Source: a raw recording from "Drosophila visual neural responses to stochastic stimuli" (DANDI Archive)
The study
The authors alter ion channel expression in single cell types of the fly's motion-detection circuit, and ask how the timing of excitatory and inhibitory inputs sets the speed tuning of the direction-selective T4 (light edges) and T5 (dark edges) neurons.

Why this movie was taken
It is one of many recordings made to compare T4/T5 responses between manipulated and control flies; it was not picked for what it shows. By its label (T4T5_GC6f_Mi1) it is a genetic control: Mi1 driver with no manipulation. The optic lobe of a living female Drosophila is imaged by two-photon microscopy (930 nm); T4 and T5 express GCaMP6f, brighter as calcium rises. Left: fluorescence, fixed contrast. Right: dF/F against each pixel's 25th percentile in this clip, -55.0% (black) to +425.7% (white), dim pixels damped. Clip 0 to 59.69 s, 195 frames, each averaging 4 raw frames (about 0.31 s, assuming 13 Hz; the series header says 3 Hz), from the first 780 of 11199; faster changes are blurred. Visual stimuli were used in the session, but what was shown and when is not stored. Scale and orientation unknown. Motion correction can leave black margins and jumps; horizontal stripes or uniform flicker are probably stray stimulus light.

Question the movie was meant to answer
In this control fly, does T4/T5 calcium change during the session, and if so where and when?

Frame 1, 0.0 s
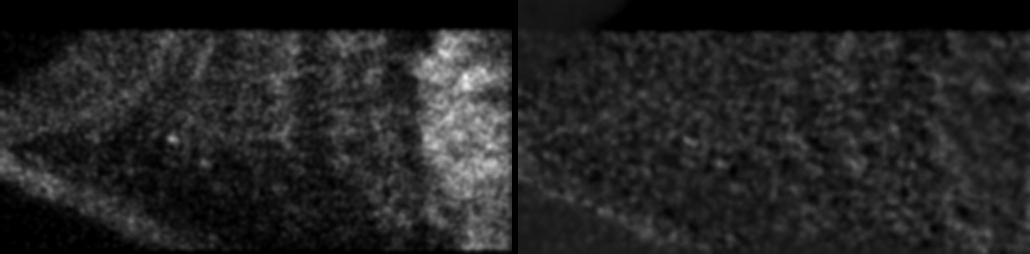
T4 and T5 are the first direction-selective neurons in the fly's ON and OFF motion pathways. From other work, T4 dendrites in medulla layer 10 collect light-edge signals, including cholinergic excitation from Mi1, while T5 dendrites in lobula layer 1 collect dark-edge signals. Each cell combines excitatory and inhibitory inputs with different positions and delays, so motion in its preferred direction drives it most strongly. Both types send axons to the lobula plate, where four layers each represent one direction. The study changes channels in single cell types to test how input timing sets speed tuning; this fly, with a Mi1 driver but no manipulation, gives the normal reference.

GCaMP6f labels a densely bright tissue block, a broad, dimmer, faintly striped region beside it, and a separate oblique band. The block is probably T4/T5 cell bodies, which in other work sit in the cortex just behind the lobula plate (PMC6338461); the stripes beside it would then be lobula plate layers, and the band a dendritic layer. Without orientation I cannot tell T4 from T5. Brightness here mixes expression, cell density and resting calcium, so the bright block is not necessarily active.

The neurons appear near baseline: dF/F is low and grainy throughout, and the small spots in the close-up do not stand out from noise. No coordinated calcium response is visible yet.

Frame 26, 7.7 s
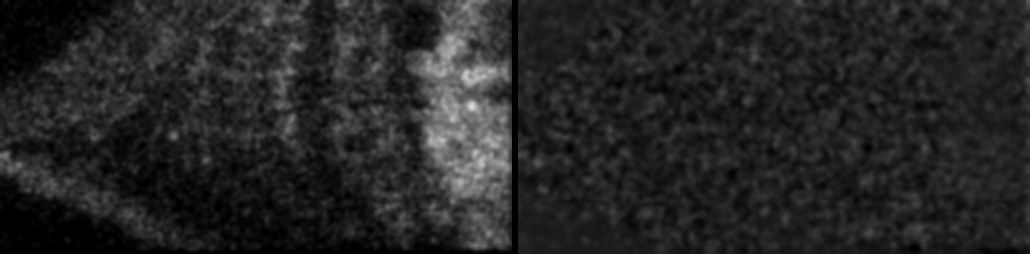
T4 and T5 stay near baseline through the first 7.7 s. The bright block and the dimmer striped region keep their relative brightness, and dF/F remains fine grain with no patch or layer rising together. The small bright point inside the block at 7.7 s is not a convincing calcium event: similar points appear at other places and vanish, and dF/F shows no matching rise. The early displacement of the tissue is motion or its correction, not a response.

The faint stray light in the empty space outside the tissue also holds constant, so the overall brightness of the stimulus screen probably does not change. This quiet would fit a blank or static screen, or motion that leaves mean brightness alone and lies outside the imaged cells' receptive fields or away from their preferred direction. In other work, T4 and T5 show little calcium signal without suitable moving edges, probably because their excitatory inputs do not coincide strongly enough to drive them. Weak responses could also be hidden by the noise and the wide dF/F scale. The block's steady brightness supports dense labelling or resting calcium rather than evoked activity.

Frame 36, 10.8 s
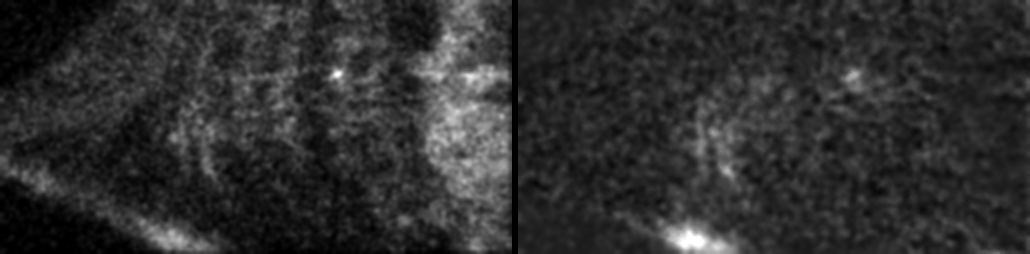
T4 and/or T5 neurons now show their first calcium response, and it is local and staggered. From 8.6 to 8.9 s a weak patch, about a quarter above rest, appears in the part of the terminal region farthest from the upper tissue edge. By 9.8 s a thin process in the striated region rises above the noise, joined by a faint patch nearer the bright block. That patch strengthens by 10.2 s and then shrinks toward one bright spot, while by 10.8 s neighbouring parallel processes light up and a short segment of the oblique band rises severalfold. The block itself barely changes.

The likely cause is a moving light edge that depolarises columns one after another and opens voltage-gated calcium channels: from about 9 s the stray light outside the tissue begins a slow, steady rise, as expected when brightness spreads gradually over the stimulus screen. That leak is smooth and diffuse, so it cannot itself produce these sharp, local signals. Because these neuropils are retinotopic, the stagger could reflect the edge crossing neighbouring receptive fields. The strong band segment may be a dendritic layer, perhaps of T4, and the thin processes axons or connecting neurites, but I cannot confirm this.

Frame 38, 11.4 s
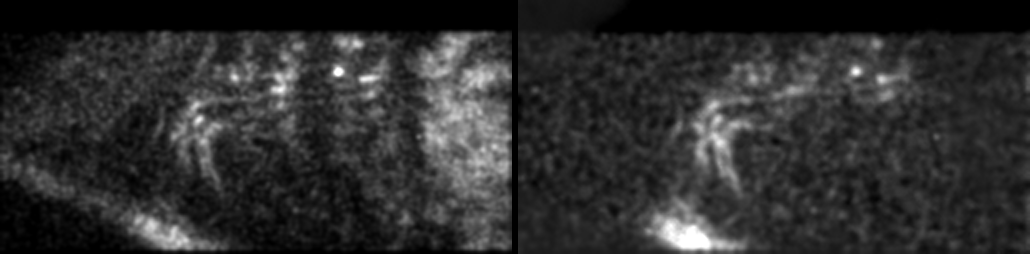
T4/T5 calcium is spreading from isolated points into a connected set of fibres. The parallel processes beside the active band segment become distinct by 11.1 s. By 11.4 s they are stronger and curve into thin fibres that lead toward bright spots in the striated region, while the band segment reaches about four times above rest. The densely labelled block shows almost no dF/F rise yet.

This layout suggests dendrites in the band, axons in the curved fibres and terminals in the spots, the latter perhaps in lobula plate layers. The block's weak response fits cell bodies, because somatic calcium signals are often small. The build-up probably reflects more cells being recruited and calcium accumulating, since voltage would cross one cell in milliseconds.

The blank margin at 11.4 s comes from undoing a registration jump; tissue landmarks stay aligned, so sideways motion does not explain the new fibres. A small focal change could still sharpen some of them.

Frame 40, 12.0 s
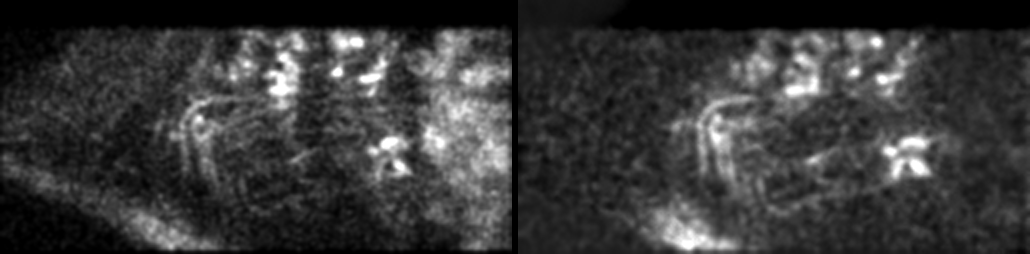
A second set of T4/T5 axons has been recruited at a different place in the tissue. A cluster beside the bright block, silent at 11.4 s, is faint at 11.7 s and among the brightest structures by 12.0 s, with a thin active fibre running toward it. The earlier spots also brighten and become branched clumps, supporting their reading as axon terminals, where calcium entry would drive transmitter release. The block now rises by about 15%, far less than the terminals, consistent with a small calcium signal reaching cell bodies, though scattered light or slight movement could contribute.

The active clumps sit at several depths between the fibre bend and the block, so terminals in more than one lobula plate layer are probably active. The new cluster is displaced along that axis of layers and also along the layers themselves, probably meaning another part of the visual field is now stimulated.

Meanwhile the oblique band segment dims from its 11.4 s peak, perhaps because its dendrites' input has passed while GCaMP6f in other cells or terminals is still rising. The tissue stays aligned over this interval, so these local onsets are not displacement.

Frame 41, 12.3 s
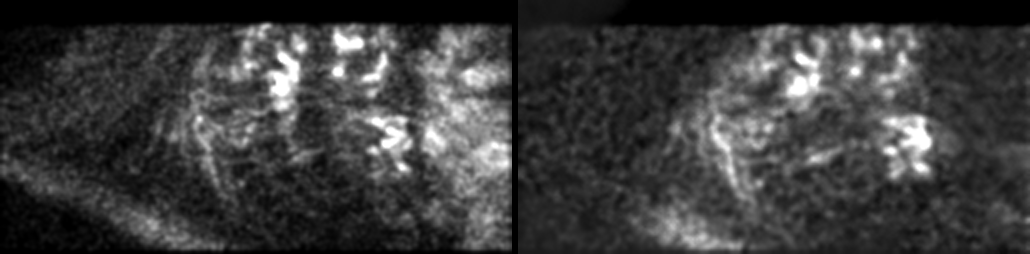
The newest set of T4/T5 terminals is still recruiting or loading calcium, while the band that probably holds their dendrites keeps dimming. Beside the bright block, the separate lobes seen at 12.0 s have expanded into a larger, nearly continuous clump, extending along the face of the block rather than into it. This fits neighbouring columns joining within one lobula plate layer, probably as the stimulus moves across adjacent receptive fields. Calcium accumulating in the same terminals, or GCaMP6f's slow rise, could add to it.

Older terminals do not change together: those nearest the fibre bend stay strong, while one bright spot nearer the block weakens. Such independent timing argues against a global light artefact.

The hooked parallel fibres have given way to one straighter, oblique fibre. The tissue does not move sideways between these frames, so either different axons are now active or a slight focal change has brought others into view. The block has risen by about a fifth, a modest signal if it holds cell bodies.

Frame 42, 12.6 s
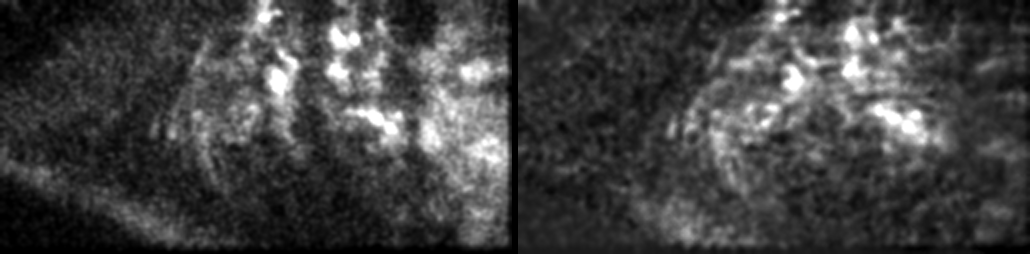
T4/T5 terminals reach their peak as a population: terminals nearest the fibre bend and those in the third of the four bands are at their strongest now, while the second and fourth have just passed their maximum. All four bands, probably the four lobula plate layers, are active together. Terminals at the upper tissue edge are also bright, but they lay under a blank margin a moment earlier, so their onset cannot be timed.

The clump beside the bright block contracts from a broad mass into a narrower oblique row of spots within 0.3 s, lying nearer the upper edge. The tissue shifts slightly here, but by much less than this change, so GCaMP6f decay in some terminals, activity passing to neighbouring columns, or a change of focal plane must contribute. The curved parallel fibres return as the straight fibre fades, which keeps focus a possibility.

The presumed dendritic band dims further while terminals remain bright. This fits dendritic input fading while axonal calcium lingers or the stimulus drives other columns. The block peaks too, a little over a quarter above rest; that would be a small somatic signal, though neighbouring bright terminals may scatter light into it.

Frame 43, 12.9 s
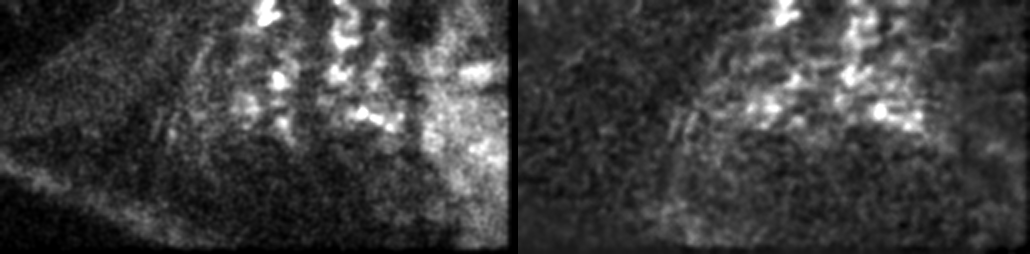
T4/T5 calcium is now falling unevenly: the connecting fibres and one large terminal fade, while other terminals stay loaded. The curved axons below the middle-depth terminals almost vanish in dF/F, and the large terminal nearby shrinks to a small bright core. Neighbouring terminal spots barely move over the same 0.3 s, so in-plane displacement cannot explain this loss, although a small focus change still could. The speed fits GCaMP6f decay after drive to those cells drops.

Thin axons may clear calcium sooner because of their high surface-to-volume ratio, whereas terminals carry larger signals and may still be driven. The terminals nearest the fibre bend and those beside the cell-body block remain bright at several depths, so the response has not ended. The presumed dendritic band is only weakly raised, consistent with fading input there.

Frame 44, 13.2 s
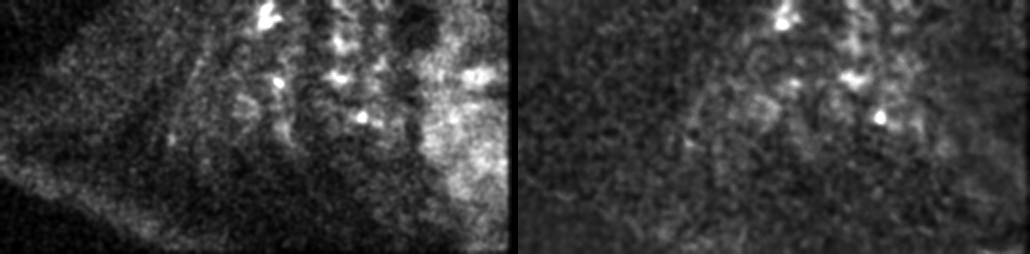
T4/T5 calcium is now falling across most of the active terminals, so the response is shrinking to a few of the strongest sites. Beside the cell-body block, the oblique row of spots collapses to one intense terminal whose neighbours fade in place. The middle-depth clumps dim to diffuse remnants around a compact branched terminal, and the terminal nearest the upper edge of the imaged tissue stays bright. The block is still about a quarter above its resting level, so this is not general dimming; if that is somatic calcium, it falls more slowly than in the terminals.

Excitatory drive has probably dropped in most of these cells, letting pumps and exchangers clear calcium while GCaMP6f releases it over a few hundred milliseconds. The surviving terminals may have loaded more calcium or still be driven; their clipped brightness could also hide a decline. The presumed dendritic band has fallen to less than a fifth of its peak, consistent with most of its input having ended.

Focus may exaggerate the loss: the parallel fibres give way to a straighter one, as at 12.3 s.

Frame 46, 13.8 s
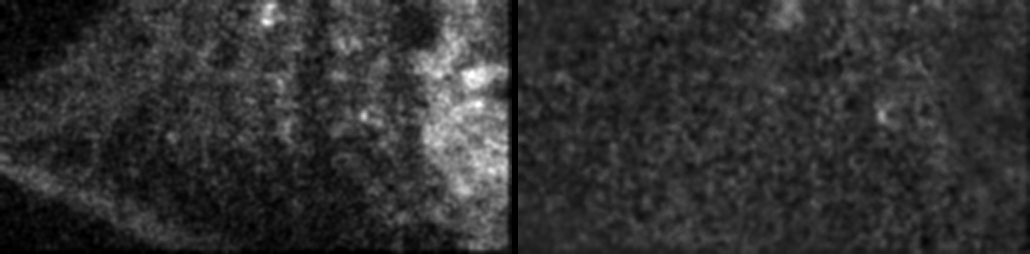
The T4/T5 response is ending: terminals at every active depth return almost to baseline within about 0.6 s. By 13.5 s the intense terminal beside the cell-body block and the middle-depth clumps have lost most of their dF/F, while the terminal at the upper edge stays strong for one more frame before dropping. At 13.8 s only faint remnants persist at these two sites. Several spots fade in place, so calcium decline explains this better than tissue shift, although a slight focus change may contribute by 13.8 s. The block is still about 12% above rest, as expected if cell bodies clear calcium more slowly than small terminals.

Recruitment was staggered over seconds, but the loss is nearly shared across depths. Drive to these cells therefore probably stopped together. The stray light outside the tissue is close to its new, brighter plateau at this moment, which fits a light edge completing its sweep or leaving these receptive fields. Calcium extrusion and GCaMP6f unbinding would then set the decay, with more heavily loaded terminals clearing last. The rapid fall beside the block weakens my suggestion that this terminal was still driven at 13.2 s. The main bout lasted about 4 s and was reversible.

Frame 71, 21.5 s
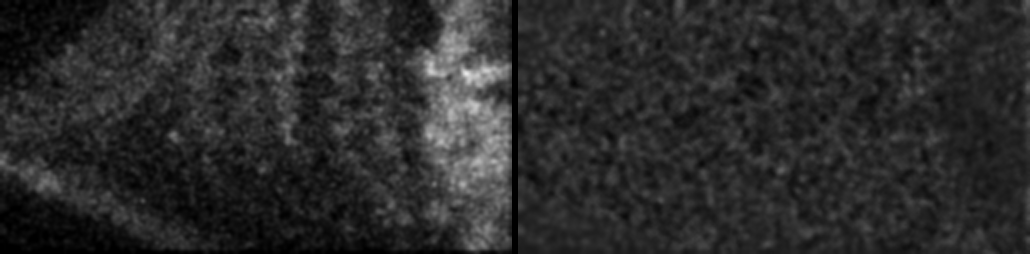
T4 and T5 have returned to rest and stay there, with no new calcium response evident from 15.1 to 21.5 s. The last two loaded terminals, at the upper edge and beside the cell-body block, are all but gone from dF/F by 15.1 s, and the block's slower rise is back near its resting level by about 16 s. No terminal, fibre or part of the presumed dendritic band then rises above the noise. The cells therefore cleared their calcium without a lingering plateau or rebound, as expected if drive stopped and pumps and exchangers caught up.

The stray light outside the tissue is steady until about 20 s but higher than before the bout, then starts to fall. The screen was therefore probably brighter and static for most of this time. T4 and T5 stay quiet under steady light as they did under the dimmer screen, so they report moving edges rather than brightness itself. The faint overall lift of dF/F in dim tissue is that stray light, not calcium. A brief or weak event could still be missed.

At rest, faint parallel bands remain where the terminals lit up, which fits stacked lobula plate layers holding GCaMP6f-labelled but inactive terminals.

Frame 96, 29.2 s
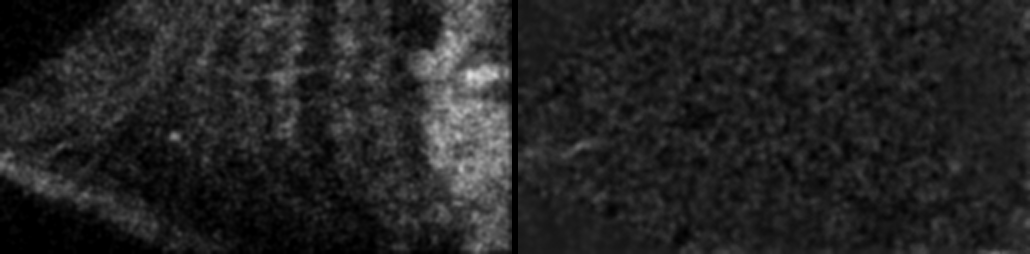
T4/T5 cells give a second response, weaker than the first and in different places, while the stray light falls: it drops from about 20.5 s to its dim level by about 26.5 s, as expected when a dark edge sweeps the screen. From 23.7 to 24.0 s a patch of the broad neuropil on the far side of the fibre bend rises, together with a row of terminals in the layer nearest the cell-body block. By 24.9 s both signals have moved toward the upper edge of the tissue, and the near end of the oblique band has joined. Only faint traces remain at 26.8 s, and the cells are near baseline by 28.0 s.

The neuropil and band rise by roughly half and the terminals by about 30% on average, well above noise. Their paired displacement suggests that the edge crossed neighbouring retinotopic columns, driving dendrites and their terminals in register. Because the broad neuropil was silent while the light rose and responds as it falls, it probably holds T5 dendrites in lobula layer 1. The band's far end, strong in the first bout, is silent now, but its near end responds, so I cannot assign the whole band to T4.

At 29.2 s one thin curved neurite beside the band brightens. It may be active, but a focus change could also reveal it.

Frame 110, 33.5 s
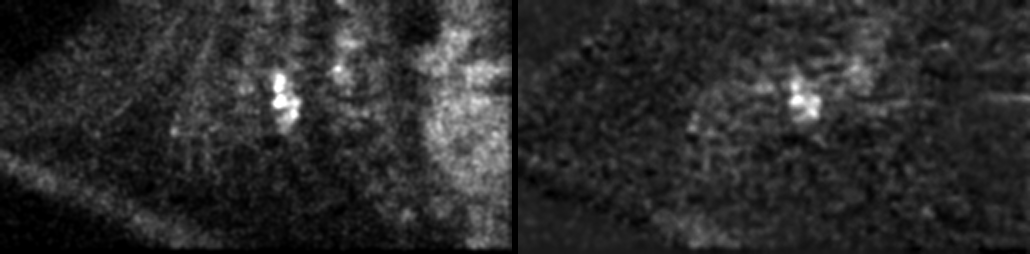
T4/T5 cells begin a third response, this time strongest in terminals of one middle-depth layer, the second from the fibre bend. The stray light outside the tissue starts to rise again at about 33 s, so another light edge is probably entering the screen. After quiet through 32.0 s, a faint patch nearer the cell-body block and a weak arc toward the fibre bend rise at 32.9 s. By 33.5 s a lobed cluster in the middle layer far exceeds both, while the block-side patch spreads modestly and fine fibres near the bend brighten. The lobes probably are neighbouring terminals or branches loading calcium together.

If these are lobula plate layers, each tuned to one direction, the imbalance suggests motion close to the middle layer's preferred direction, with weaker drive to others. Receptive-field position could also explain it.

The tissue shifts slightly by 33.5 s, so the newly sharp fibres and part of the raised edge of the presumed dendritic band may be displacement; activity had already begun at 32.9 s. The neurite seen at 29.2 s faded by about 30 s, before the light rose, so it did not start this bout.

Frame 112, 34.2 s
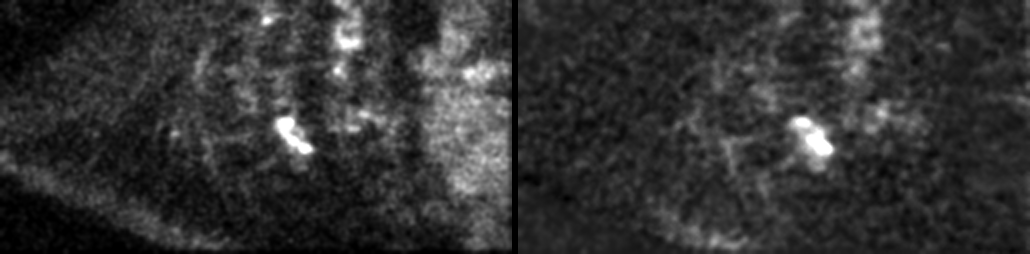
T4/T5 activity is moving along the middle-depth layer while a layer nearer the cell-body block is recruited. In the middle layer, the terminals nearest the upper edge fade by 33.8 s as a thin oblique process beyond them lights up. By 34.2 s that process has filled into a saturated row of swellings. The block and nearby spots hardly move, so in-plane displacement cannot explain this progression. It suggests excitation passing to neighbouring retinotopic columns, so the lobes I described as loading together are probably separate terminals or branches driven in sequence.

Nearer the block, one terminal flares at 33.8 s and weakens by 34.2 s, while clumps toward the upper edge strengthen. Layers peaking at different positions do not fit one edge driving them all equally; direction tuning or a spatially complex stimulus could separate them.

The fine fibres change pattern, so a focus change may contribute. The far end of the presumed dendritic band stays modestly raised, consistent with continuing input.

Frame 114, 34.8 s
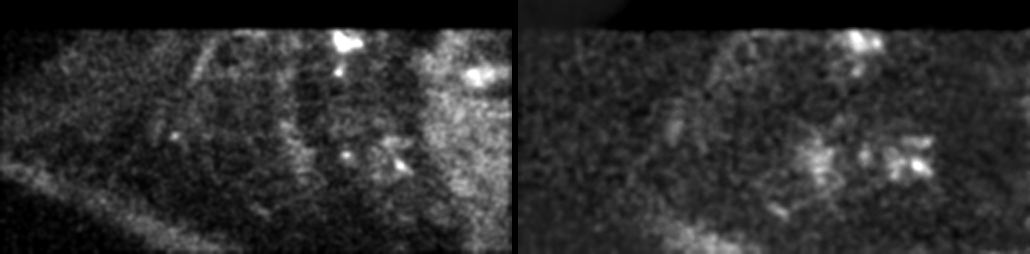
T4/T5 activity is handing over from the middle-depth layer to terminals nearer the cell-body block. At 34.5 s the saturated middle-layer row resolves into several lobes and extends slightly farther from the upper edge, continuing its earlier progression. By 34.8 s it has dropped to a diffuse remnant, while beside the block a faint arc becomes a compact bright terminal with weaker neighbours. The terminals at the upper edge stay strongly loaded, so this is not a shared decline. Drive has probably moved to cells with a different direction preference or receptive-field position, leaving the middle terminals to clear calcium.

The far end of the presumed dendritic band stays at one to two times above rest throughout, so input there continues. Inside the block, a few structures near its upper part, probably cell bodies, rise by more than a quarter while the rest of the block rises only about 5%. Such a local rise suggests calcium in the cell bodies of some responding neurons.

The blank margin comes from undoing a registration jump; landmarks stay aligned and a steady bright point keeps its sharpness. The handover is therefore probably real calcium change, although the thin looping fibre beside the remnant may also depend on focus.

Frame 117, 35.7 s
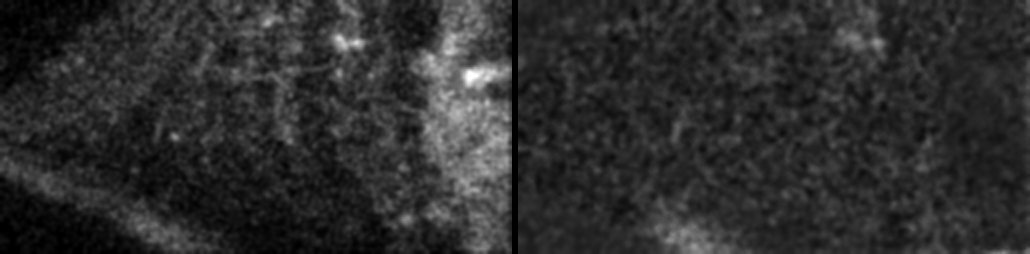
The third T4/T5 response is ending as terminals clear calcium in sequence rather than together. The middle-layer remnant fades first, by 35.1 s. The compact terminal beside the cell-body block is still strong then but nearly gone by 35.4 s, and the upper-edge terminals decline more gradually, leaving a faint trace at 35.7 s. Drive to these cells has probably stopped, with extrusion and GCaMP6f unbinding setting the fall; the slowest terminals may have loaded more calcium or lost their input later.

The looping fibre largely fades over the same period, through either focus or decay. The bright structures in the upper part of the block are falling too, but are still about 16% above rest at 35.7 s, again slower than most terminals.

Unlike in the first bout, the far end of the presumed dendritic band outlasts most terminals: it stays near its peak until 35.4 s and is still about double its resting level at 35.7 s. Its dendrites may still receive input too weak to load terminals in this plane, or their terminals may lie outside it.

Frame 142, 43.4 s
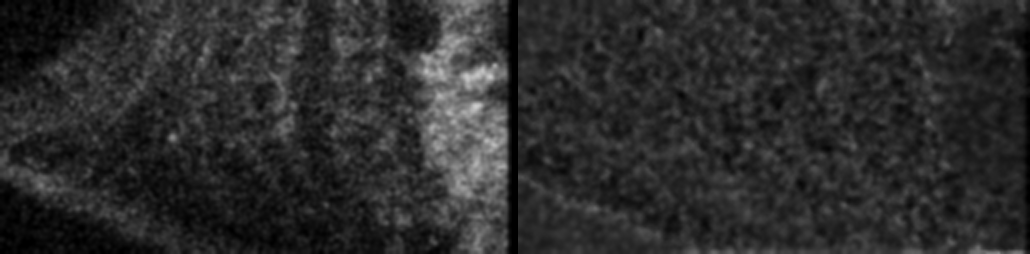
T4 and T5 complete the third response and return to rest. The far end of the presumed dendritic band, still well raised at 35.7 s, keeps only a small remnant at 36.9 s and is near baseline by 38.2 s. The last upper-edge terminals fade by 36.9 s. The band's late signal was therefore a fading tail, from brief remaining input or slow calcium clearance, rather than sustained drive.

One compact spot beside the cell-body block, far from the upper edge, lights up at 36.0 s to about three times its usual contrast, stays raised until 36.9 s and is gone by about 37.5 s. It is probably a late terminal. It lies farther along the direction in which this bout had been travelling, so the edge may have reached one more retinotopic position as it left.

The stray light settles on its bright plateau by about 37 s and holds there, and no further bout is evident through 43.4 s. This again fits cells that respond while an edge moves and fall silent under a static screen. The thin raised edge along the band after 40.9 s fits slight tissue drift better than dendritic calcium, since the band itself does not brighten.

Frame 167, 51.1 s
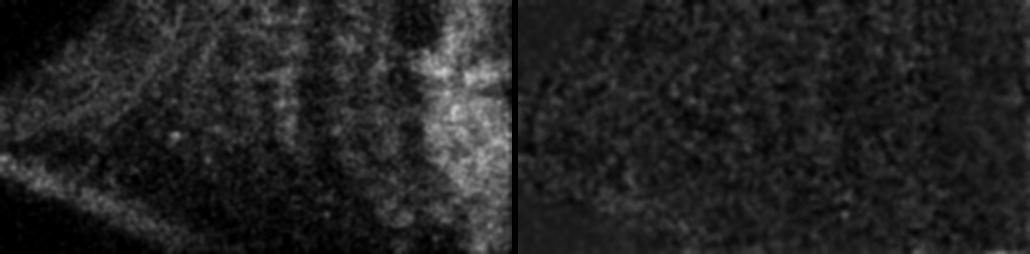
T4/T5 cells give a fourth response, short but clear, then return to rest. The stray light falls from about 44.5 to 51 s, so this is probably another dark edge. At 45.8 s the broad neuropil beyond the fibre bend rises as a diffuse patch with one compact terminal. The response peaks at 46.2 to 46.5 s: the neuropil nearly doubles, a thin curved fibre lights up between the fibre bend and the terminal layers, and a cluster of terminals brightens, mainly in the third layer from the bend. By 47.4 s both regions have dimmed, and the remaining activity lies farther from the upper edge.

The neuropil, fibre and terminals lighting together suggest dendrites, axons and terminals of one group of cells. As in the second response, this neuropil is active when light falls, which supports T5 dendrites there. Its shift is opposite to the second response, and the strongest terminals are in the third layer rather than the fourth. In other work layers 3 and 4 prefer upward and downward motion (PMC5582866), so the two dark edges probably moved in opposite directions.

The near half of the presumed dendritic band then rises weakly, by 20 to 40%, spreading along the band before settling by about 51 s; slight drift may add to this.

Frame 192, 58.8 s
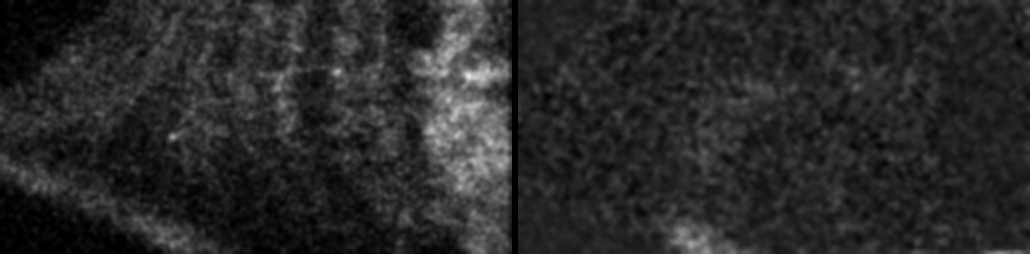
T4/T5 cells begin a fifth response after several seconds of rest. A very faint row appears low in the terminal region at 57.2 s, as it did at the start of the first bout, and faint fibres follow by 58.5 s. By 58.8 s the far end of the presumed dendritic band roughly doubles, while a faint arc appears beyond the band and a few weak spots lie nearer the cell-body block. The rise covers the band without a darkened opposite edge, so calcium entry explains it better than displacement.

The arc resembles the curved axons of the first bout, so the pattern fits band dendrites being driven while their axons and terminals have barely loaded, or too weakly to show. The stray light has begun to rise again, as in the first and third bouts. The band's far end has responded only to rising light and the broad neuropil only to falling light, which supports T4 dendrites in the one and T5 dendrites in the other.

Bouts start roughly 9 to 14 s apart, each at a change in stray light, and the cells are quiet while it is steady. Repeated moving edges are therefore a much better explanation than spontaneous activity, although the stimulus record is missing.

